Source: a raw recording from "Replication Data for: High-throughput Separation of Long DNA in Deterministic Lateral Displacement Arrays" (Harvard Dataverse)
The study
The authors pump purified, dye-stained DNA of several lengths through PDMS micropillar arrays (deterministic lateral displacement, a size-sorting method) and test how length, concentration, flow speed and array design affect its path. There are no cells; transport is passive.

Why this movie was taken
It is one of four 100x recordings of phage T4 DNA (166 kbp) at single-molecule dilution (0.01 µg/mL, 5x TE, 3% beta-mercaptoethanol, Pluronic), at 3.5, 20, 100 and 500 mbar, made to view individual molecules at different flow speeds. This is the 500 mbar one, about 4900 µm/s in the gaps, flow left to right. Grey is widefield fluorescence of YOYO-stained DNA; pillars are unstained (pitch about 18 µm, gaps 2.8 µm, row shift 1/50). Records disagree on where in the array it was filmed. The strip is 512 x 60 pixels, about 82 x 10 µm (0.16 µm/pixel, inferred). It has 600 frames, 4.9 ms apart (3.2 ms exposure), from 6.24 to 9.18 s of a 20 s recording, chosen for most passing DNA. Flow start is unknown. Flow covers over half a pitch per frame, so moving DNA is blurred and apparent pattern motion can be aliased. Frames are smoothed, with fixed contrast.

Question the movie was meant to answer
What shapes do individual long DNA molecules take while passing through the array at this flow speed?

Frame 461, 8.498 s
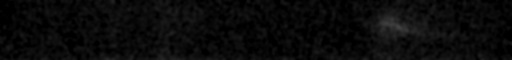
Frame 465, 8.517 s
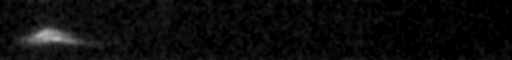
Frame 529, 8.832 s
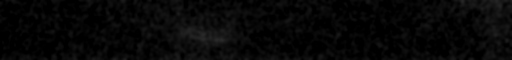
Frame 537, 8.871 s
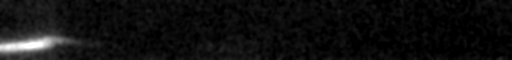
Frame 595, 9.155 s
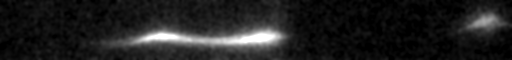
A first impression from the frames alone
A DNA body apparently several times the rigid-particle critical size still crosses between rows. Seen: a very bright body about 3 µm across comes through a slot, becomes a streak in the gap and regathers at the next crest (note 17; it sits at the second crest at 8.753 s). Established: the usual empirical formula for rigid spheres, 1.4 x gap x shift^0.48, gives roughly 0.6 µm for a 2.8 µm gap and 1/50 shift, so a rigid 3 µm object should be bumped along its row. Inference: deformation in the gap may lower the effective size enough for it to slip into the thin crossing stream. If so, the size that matters is the momentary size at the gap, not the coil size seen in the slot.

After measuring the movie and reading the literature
A bright DNA body slips between pillar rows
In fast flow, one very bright DNA body drifted down the narrow slot between two pillars into the neighbouring lane, at the speed expected of fluid leaking between lanes, but whether it was truly too large for that route, and whether thinning let it in, could not be settled from this clip.

The array sorts by nudging large objects along tilted lanes, while a thin share of fluid, one fiftieth per row, leaks sideways through the slots between pillars. A hard sphere above about 0.6 µm should not enter that leak. The first reader saw a bright DNA body that seemed to do so.

The tests that would decide the matter either failed or cannot be run. Size came out against the claim: when dimmer bodies from the same slots are brightened and clipped like the bright one, most look just as large, and before brightening one of them fits the same 1.3 by 2 µm. Nothing in a slot fitted below about 1.1 µm, so the critical size is beyond reach in these smoothed, partly defocused, clipped frames. The gap where the body entered the leak lies above the strip, so thinning at entry was never seen.

What is seen, in one event, is the crossing itself. The body enters the top of slot 1 at frames 502-503, descends until 510, joins the lane, streaks, regathers at the next slot mouth and streaks away. Its slot speed, 89-153 µm/s, suits the leak's expected 98 µm/s (expectation inferred). A thin leading strand shows that it is flexible DNA. Repeated frames, splicing and aliasing do not produce this motion; clipping and smoothing do inflate the size. The excerpt was chosen for the most passing DNA, so rates are not representative.

It is not alone. In the four readable slots, 8 of 8 tracks go down. The others measured carry four or more times less light and may be fragments, which is untested. The bright body's light is ordinary for objects in this movie.

Thinning in the gap remains plausible, but end-first entry would look the same, and the next gap shows 1.3-2.1 µm, limited by blur. No bright descent was found at 20 or 3.5 mbar, and 100 mbar could not be tested; slow transit makes this weak.

The idea is known. The source uses the same threshold, reports partial displacement of this DNA at mm/s and cites thinning below the critical size. Blood cells show the same shear-dependent apparent size (PMC4213443). What is left is one filmed passage, with its route and speed.

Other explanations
(1) End-first entry: part of the chain entered the leak and the rest was reeled through, with no whole-body thinning. About 15%. The leading strand at 508-510 fits equally well.
(2) Apparent size from clipping, smoothing and defocus: a body not much above the critical size, needing no deformation. About 15%. Brightened dim bodies look as large. Against: its light is 4 or more times that of the dim crossers.
(3) Collision or tie to another molecule. About 8%. Overlap with long strands is seen at 511-515, after the crossing; earlier contact is out of view.
(4) Pillar defect or local widening. About 4%. Three other slots carry descending objects too; the row above is unseen.
(5) Travel over or under the pillars. About 3%. It keeps to the slot outline and leak speed.

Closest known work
Nearest: PMC9611613 (opened, source): same device and DNA, partial displacement at mm/s, and the short-axis explanation cited from Chen et al. What is left as new: one directly seen slot passage with its route and speed.
PMC4213443 (passages read): blood cells in a DLD device have an 'apparent size' that falls with shear, lowering displacement; same principle, cells instead of DNA.
PMC7770818 (review, passages read): deformable cells shrink in apparent size in the gap; T4 DNA needed PEG compaction in Chen et al.
PMC10603618 (passages read): waves and vortices in concentrated DNA; different regime.
Chen et al. and Wunsch et al. were seen only as cited in the source.

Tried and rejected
My earlier claim that this was the only large crosser: withdrawn after the brightening control. Repeated frames: none, highest neighbour correlation 0.82. Aliased motion in the slot: rejected, continuous steps of a few pixels. Rigid bead: the leading strand argues against it. Eddy: 8 of 8 tracks go down. Width below 0.6 µm in the gap: not measurable. Slow movies as a strong control: underpowered. The 3.5 mbar slot signal as a crossing: rejected on viewing. Not runnable: view of the row above, unsaturated raw data, bead or point calibration, shorter exposure.

